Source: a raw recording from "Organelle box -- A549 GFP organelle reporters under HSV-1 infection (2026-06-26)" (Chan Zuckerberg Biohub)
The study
Live A549 human lung adenocarcinoma cells, each well carrying one GFP-tagged organelle marker, are left uninfected or given mCherry-tagged herpes simplex virus 1 (HSV-1) and imaged on a spinning-disk confocal.

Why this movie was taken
It is one of 32 infected fields (wells B3, C3) filmed with this marker, alongside 9 uninfected fields (well A3), in a collection covering several organelle markers. Virus was added at MOI 3. Top left: GFP-tagged SLC3A2, a plasma membrane marker, as the archive's maximum projection, which may not span the cells' whole depth. Top right: label-free phase, one plane, reconstructed from brightfield. Bottom left: the virus's mCherry, which fills infected cells, one plane. Bottom right: Hoechst (DNA), one plane. Seven frames at 0, 3, 6, 9, 12, 15 and 18 h after virus addition; 0.352 µm per pixel. Cells can move, divide or detach unseen between frames. Fluorescence is shown with gamma 0.7 and its brightest parts can saturate; bleaching, drift and focus are uncorrected. Fields of one well may overlap and are not independent replicates. The field was not chosen for what it shows.

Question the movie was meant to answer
What, if anything, happens to the plasma membrane marker, cell shape, nuclei and viral mCherry signal over 18 h after virus is added?

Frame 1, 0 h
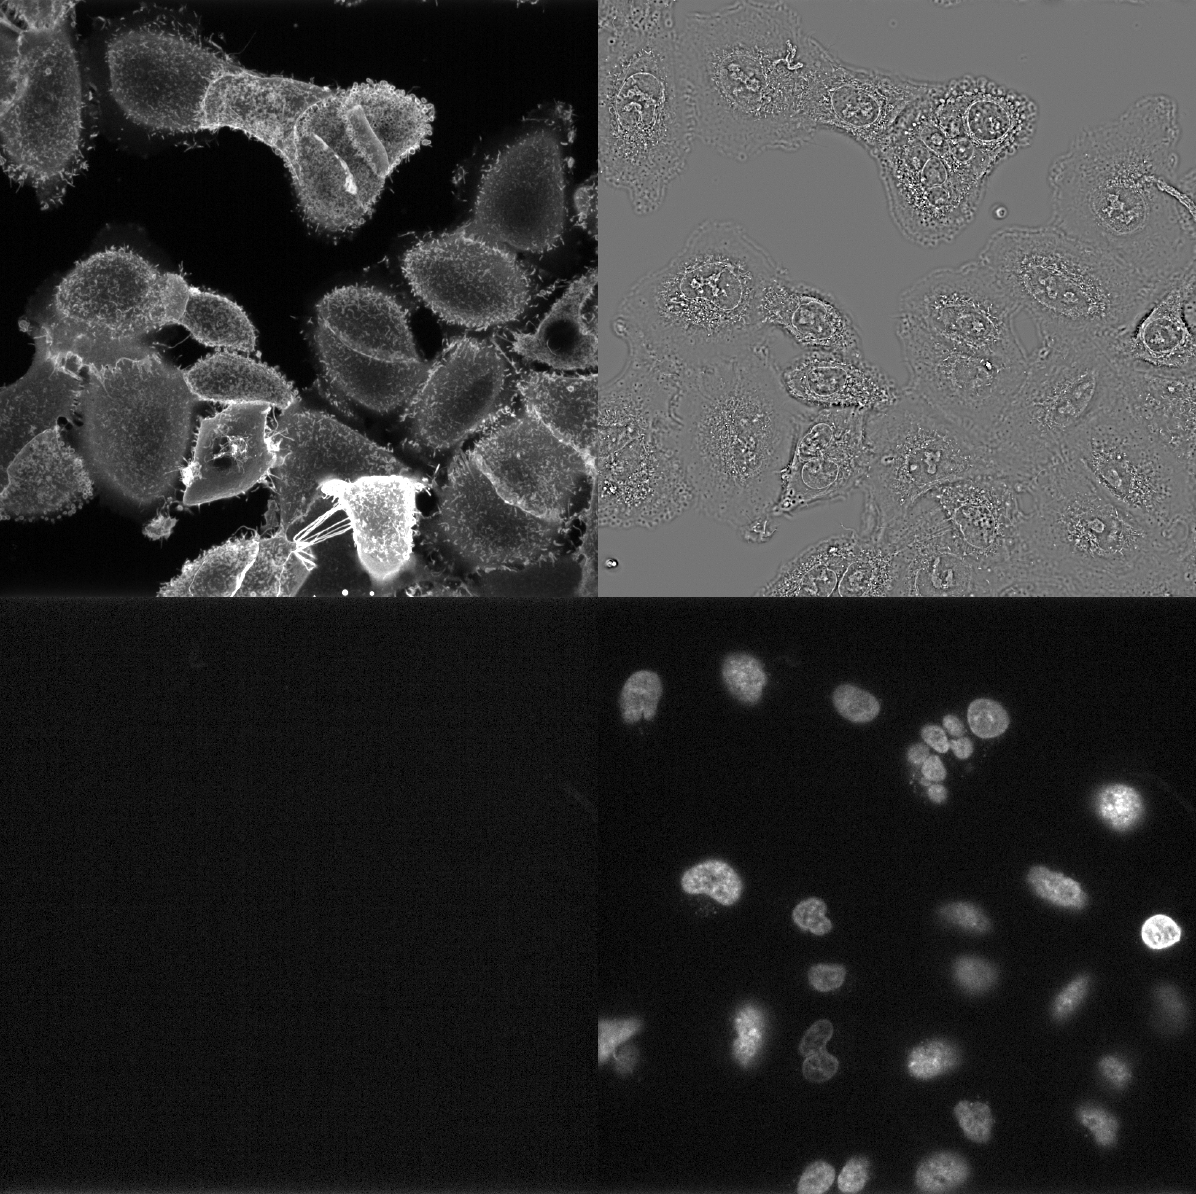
These A549 epithelial cells are spread and mostly intact, with no sign yet of viral gene expression. SLC3A2 (CD98 heavy chain) normally pairs with light chains such as LAT1 to carry amino acids across the plasma membrane, and it also binds β1 integrins. Its GFP tag outlines the cell surface here: short microvillus-like projections stud the upper faces, brighter seams mark contacts where two membranes meet, and straight membrane tethers link one very bright cell to a neighbour. Cells differ widely in label, probably through unequal expression as well as thickness in the projection.

From other work, HSV-1 fuses with the plasma or endosomal membrane, sends its capsid to a nuclear pore, and replicates its DNA in the nucleus, later putting viral glycoproteins into host membranes. At MOI 3 about 95% of cells should receive an infectious particle if delivery is random. The mCherry channel is at background, as expected before viral genes are expressed, so it cannot show who has been infected.

Most nuclei are oval with textured chromatin and phase-visible nucleoli. In the upper cluster two neighbours, divided by an SLC3A2 seam, each hold about three small nuclei, and one nucleus near the right edge is compact and bright; both precede any plausible viral effect.

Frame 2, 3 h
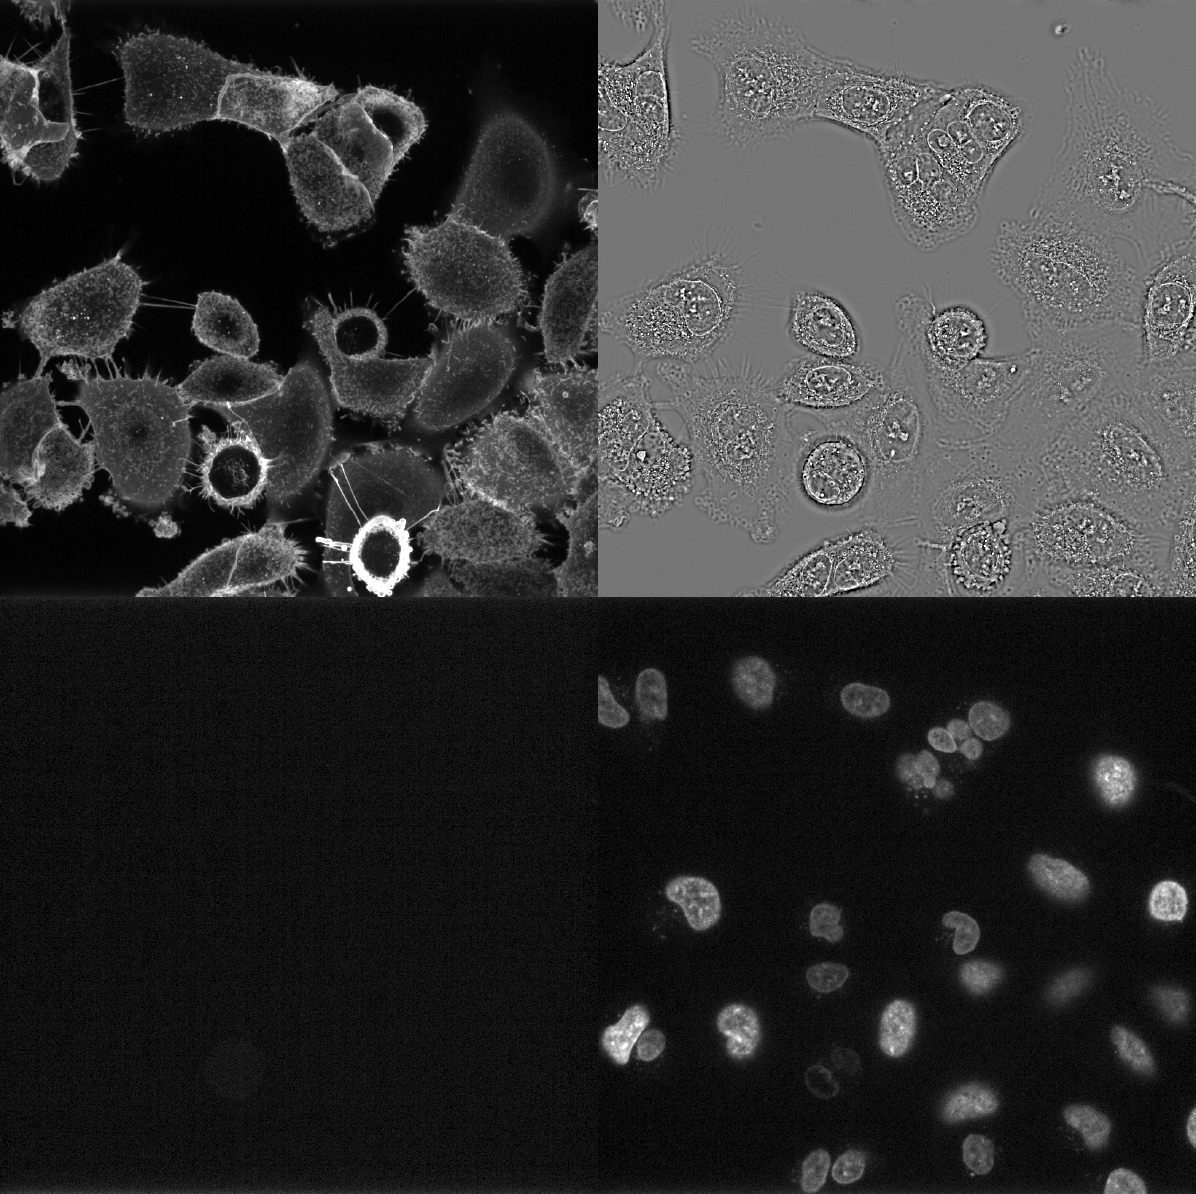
Some cells are losing their spread attachment while the first hint of viral gene expression appears. Three cells have rounded: the one with internal SLC3A2-bright structures at 0 h, the very bright cell near the bottom, and one of a central pair. SLC3A2-positive threads still anchor them, probably retraction fibres left as the edges withdrew. The dark centres probably mean the projection misses their domed tops, not that SLC3A2 was lost there. None shows condensed mitotic chromosomes, so division does not explain the rounding.

The first of these cells now carries very faint mCherry. Thickness or autofluorescence could contribute, but the other two rounded cells lack it, so early viral expression is plausible. Its dim, rim-weighted Hoechst was already visible at 0 h and cannot be attributed to infection.

Elsewhere, two left-hand neighbours have separated except for thin tethers. Early HSV-1 loosening of adhesion could explain these changes, but so could stress or ordinary motility. Most cells remain spread with oval nuclei.

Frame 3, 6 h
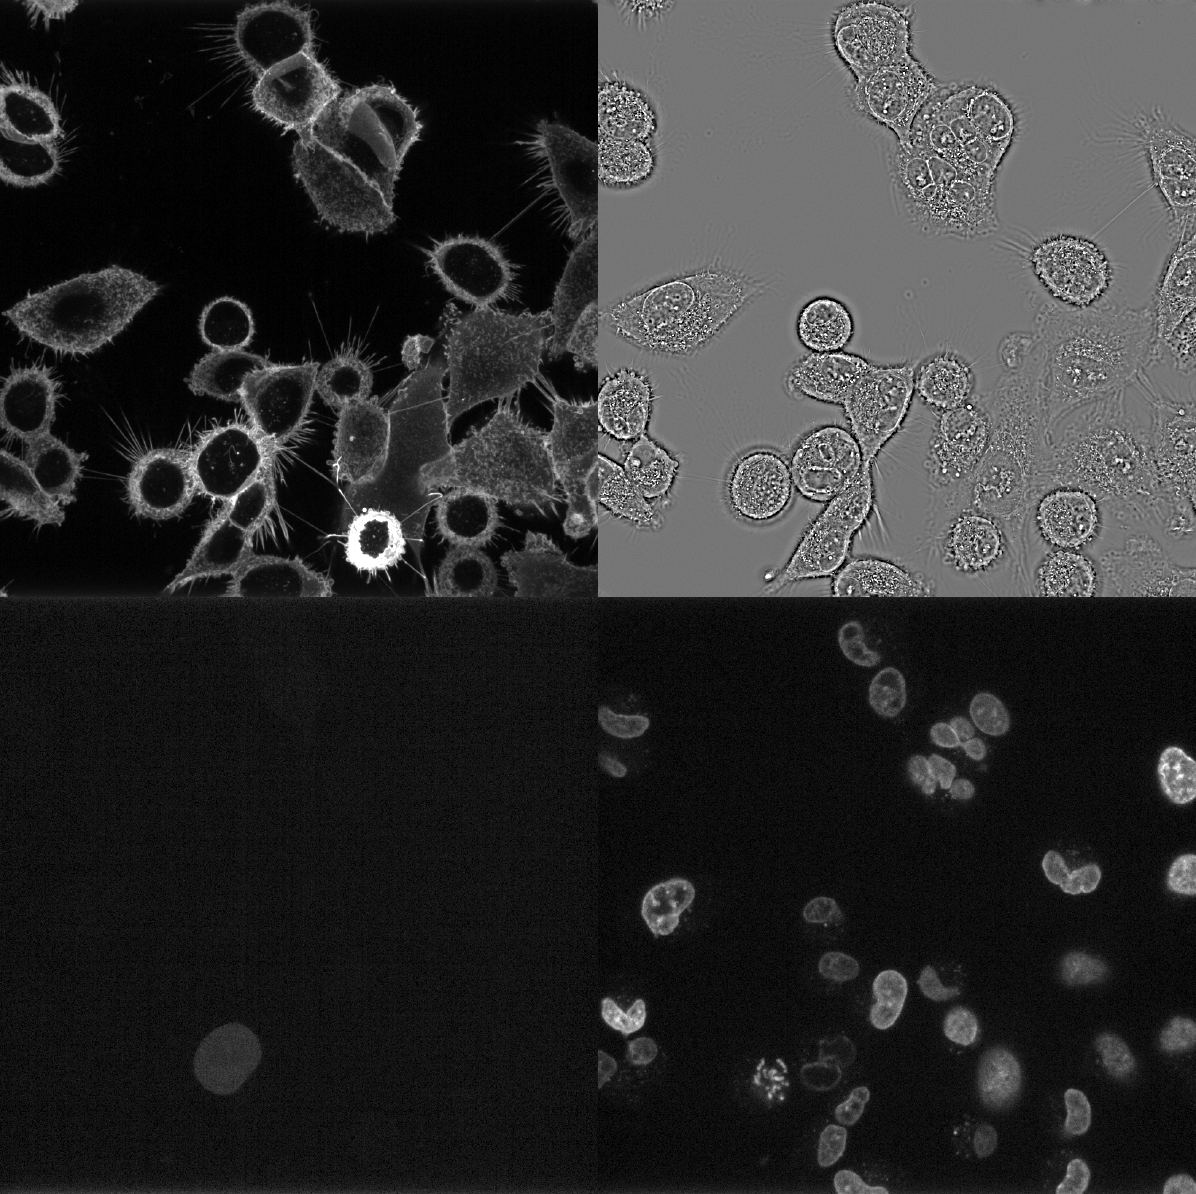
Cell rounding has spread from three cells to many, including the upper-left pair, two cells at the top of the upper chain and several along the lower edge. SLC3A2-positive retraction fibres radiate from their shrunken margins, so the membrane stays tethered to old adhesion sites as the cell bodies withdraw, probably through loss of focal adhesions and cortical contraction. Cells now cover about 42% of the field, from 67% at 0 h, whereas uninfected fields filled to 81–86% by this time. Infection is therefore a likelier cause than general stress. Flat cells remain on the right, and the two multinucleated cells stay spread. SLC3A2 signal over the field has roughly halved while uninfected fields held or gained; domed tops leaving the projection probably explain part of this.

mCherry now clearly fills the cell suspected at 3 h, and is just detectable in the two upper-chain cells. Most rounded cells still lack it, so rounding probably runs ahead of detectable reporter.

One newly rounded left-hand cell has scattered, condensed chromosomes, resembling prometaphase; mitosis probably explains its rounding. Several other nuclei are folded or lobed, perhaps deformed during retraction. A few have Hoechst-poor interiors with chromatin at the rim, including the spread left-hand cell, whose mCherry is still at background. Such nuclei are almost absent from uninfected fields, so early viral replication compartments are plausible.

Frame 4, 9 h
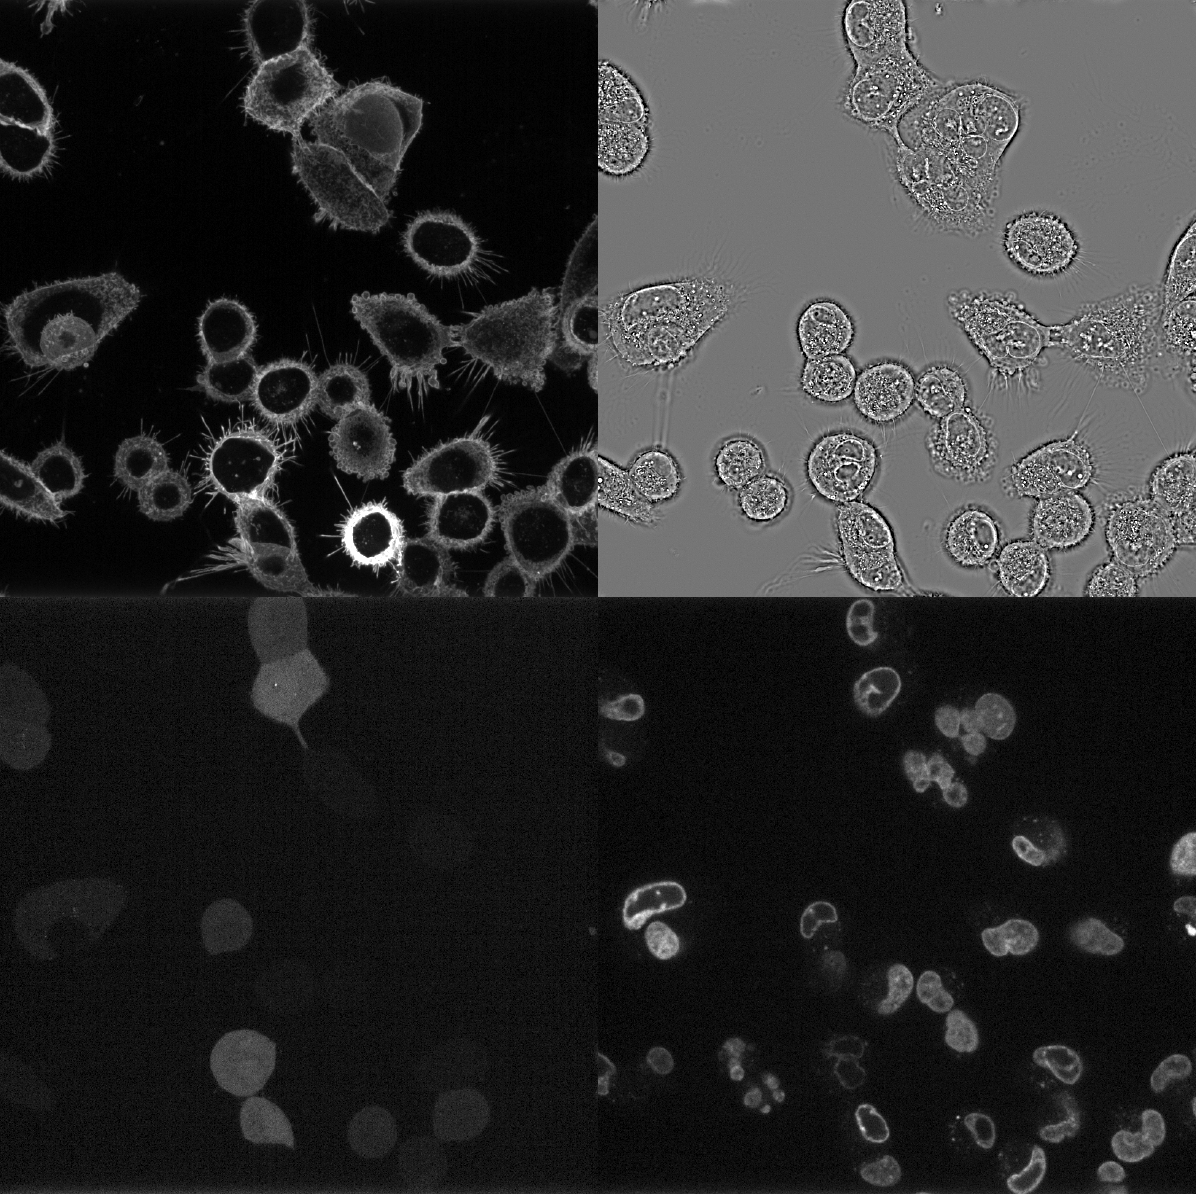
Viral gene expression has become widespread: about seventeen cells now carry mCherry at very different levels, probably reflecting differences in genome dose or in when expression began. The lower multinucleated cell is among the faintest, while its upper partner is still at background. Several cells that had rounded without reporter, including the SLC3A2-bright one, now show it, which favours infection as a cause of their rounding. The link is not strict, though, as one strongly positive cell in the upper chain is angular and partly spread.

Chromatin is pressed to the rim around Hoechst-poor interiors in several positive nuclei, about a third of those measured against almost none in uninfected fields. Expanding viral replication compartments are known to do this [PMC6832731], and are now likelier than folding alone.

The flat cells on the right have retracted, with bleb-like swellings and fibres at their edges; SLC3A2 still outlines these surfaces. The prometaphase-like cell has given way to two small mCherry-negative cells, so it probably divided; their clustered nuclear fragments suggest faulty segregation. A left-hand neighbour has apparently moved onto or into the spread positive cell, whose mCherry it locally excludes.

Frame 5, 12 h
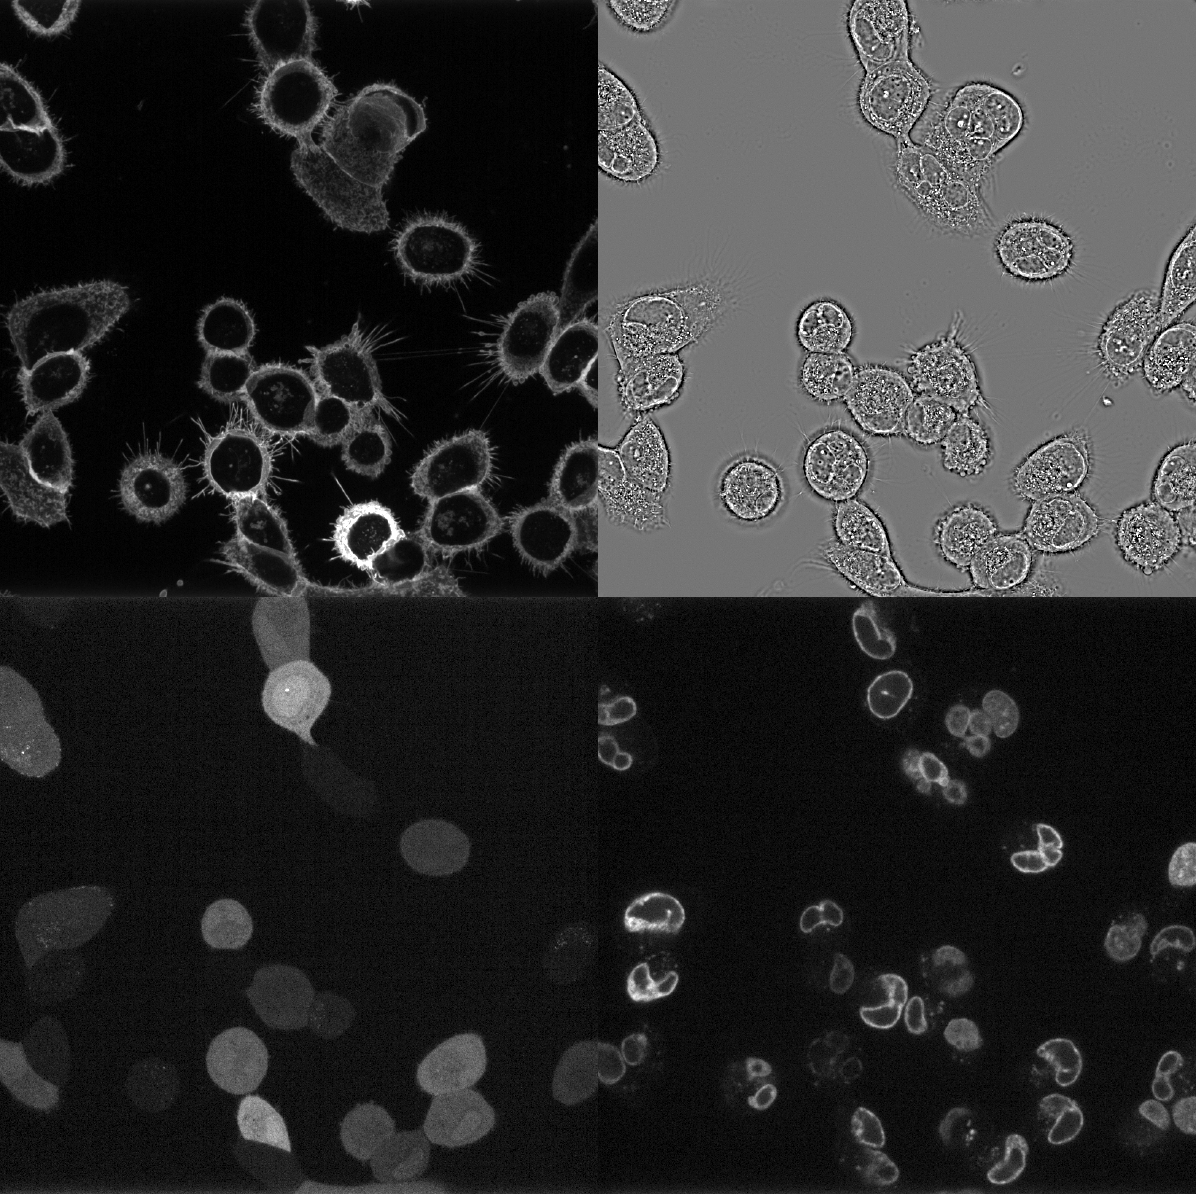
Infection has moved into a phase where viral replication reorganises most nuclei. mCherry has brightened and now marks most cells, including the right-hand pair and the lower cluster, both already faint or positive at 9 h. Many positive nuclei have become Hoechst-poor with a chromatin rim or folded chromatin bands, which fits enlarging replication compartments. The strongly positive upper-chain cell, angular at 9 h, has rounded, and mCherry is brighter in its nucleus than its cytoplasm. The two multinucleated neighbours make a useful comparison: the upper one is still near reporter background and keeps mostly textured chromatin, while the faintly positive lower one has a nucleus with a chromatin rim. Both stay largely spread, so nuclear change follows reporter more closely than rounding does.

The two blebbing cells on the right have pulled apart, leaving long SLC3A2-positive tethers; both still lack reporter. SLC3A2 still outlines cell surfaces, but internal clusters are clearer in several rounded cells, possibly from endocytosis or disrupted secretory traffic.

The presumed daughters appear to have merged into one rounded cell with two small nuclei and faint new mCherry, through cytokinesis failure or virus-driven fusion. The left-hand neighbour now lies beside the spread cell and is faintly positive, so any internalisation was not lasting.

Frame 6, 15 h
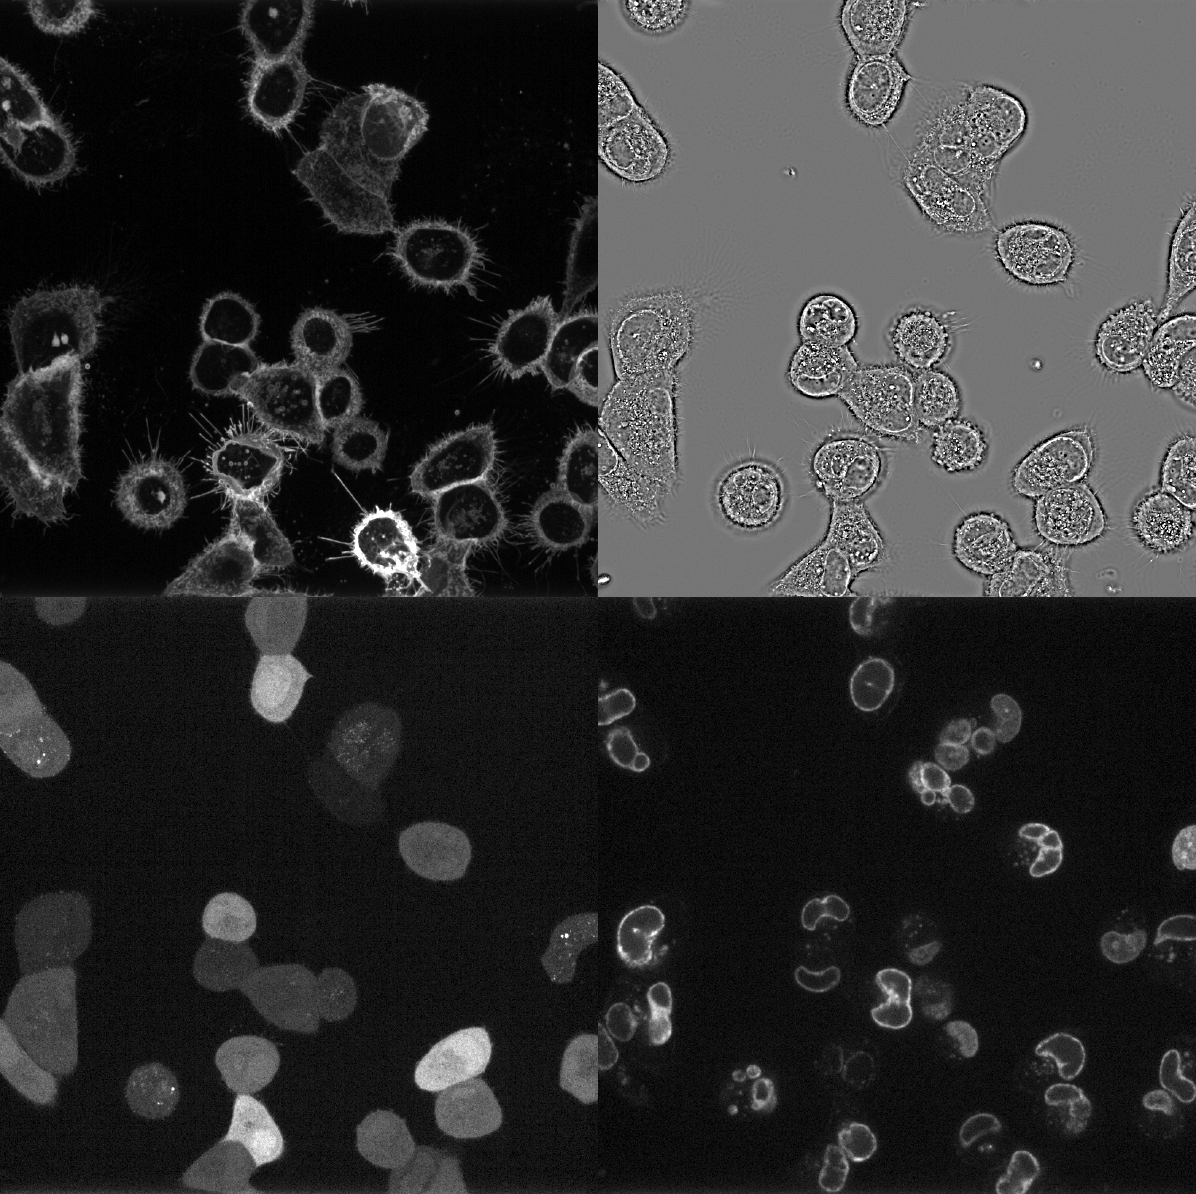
Late infection is reaching cells that had lagged. The upper multinucleated cell, near reporter background at 12 h, now carries diffuse mCherry with brighter puncta, so it was probably infected late or expressing slowly; its domed neighbour stays negative, and the lower multinucleated cell has hardly brightened. A small rounded cell in the central group has also turned positive, its chromatin thinned to a crescent, while two nearby rounded cells remain negative. Puncta in several dim cells could be viral assemblies, aggregates or endosomes.

On the left, the rounded cell and the neighbour below it seem to have become one large, spread cell, with two nuclei under even mCherry and no clear SLC3A2 seam between them. Fusion driven by viral glycoproteins is plausible, but overlap or re-spreading is not excluded. The lower-edge pair has also flattened, so rounding is partly reversible.

SLC3A2 persists at cell surfaces, but internal clusters are more prominent, suggesting continued uptake or disturbed trafficking. The upper-chain cell has shrunk, while the first reporter-positive cell has lost its round outline.

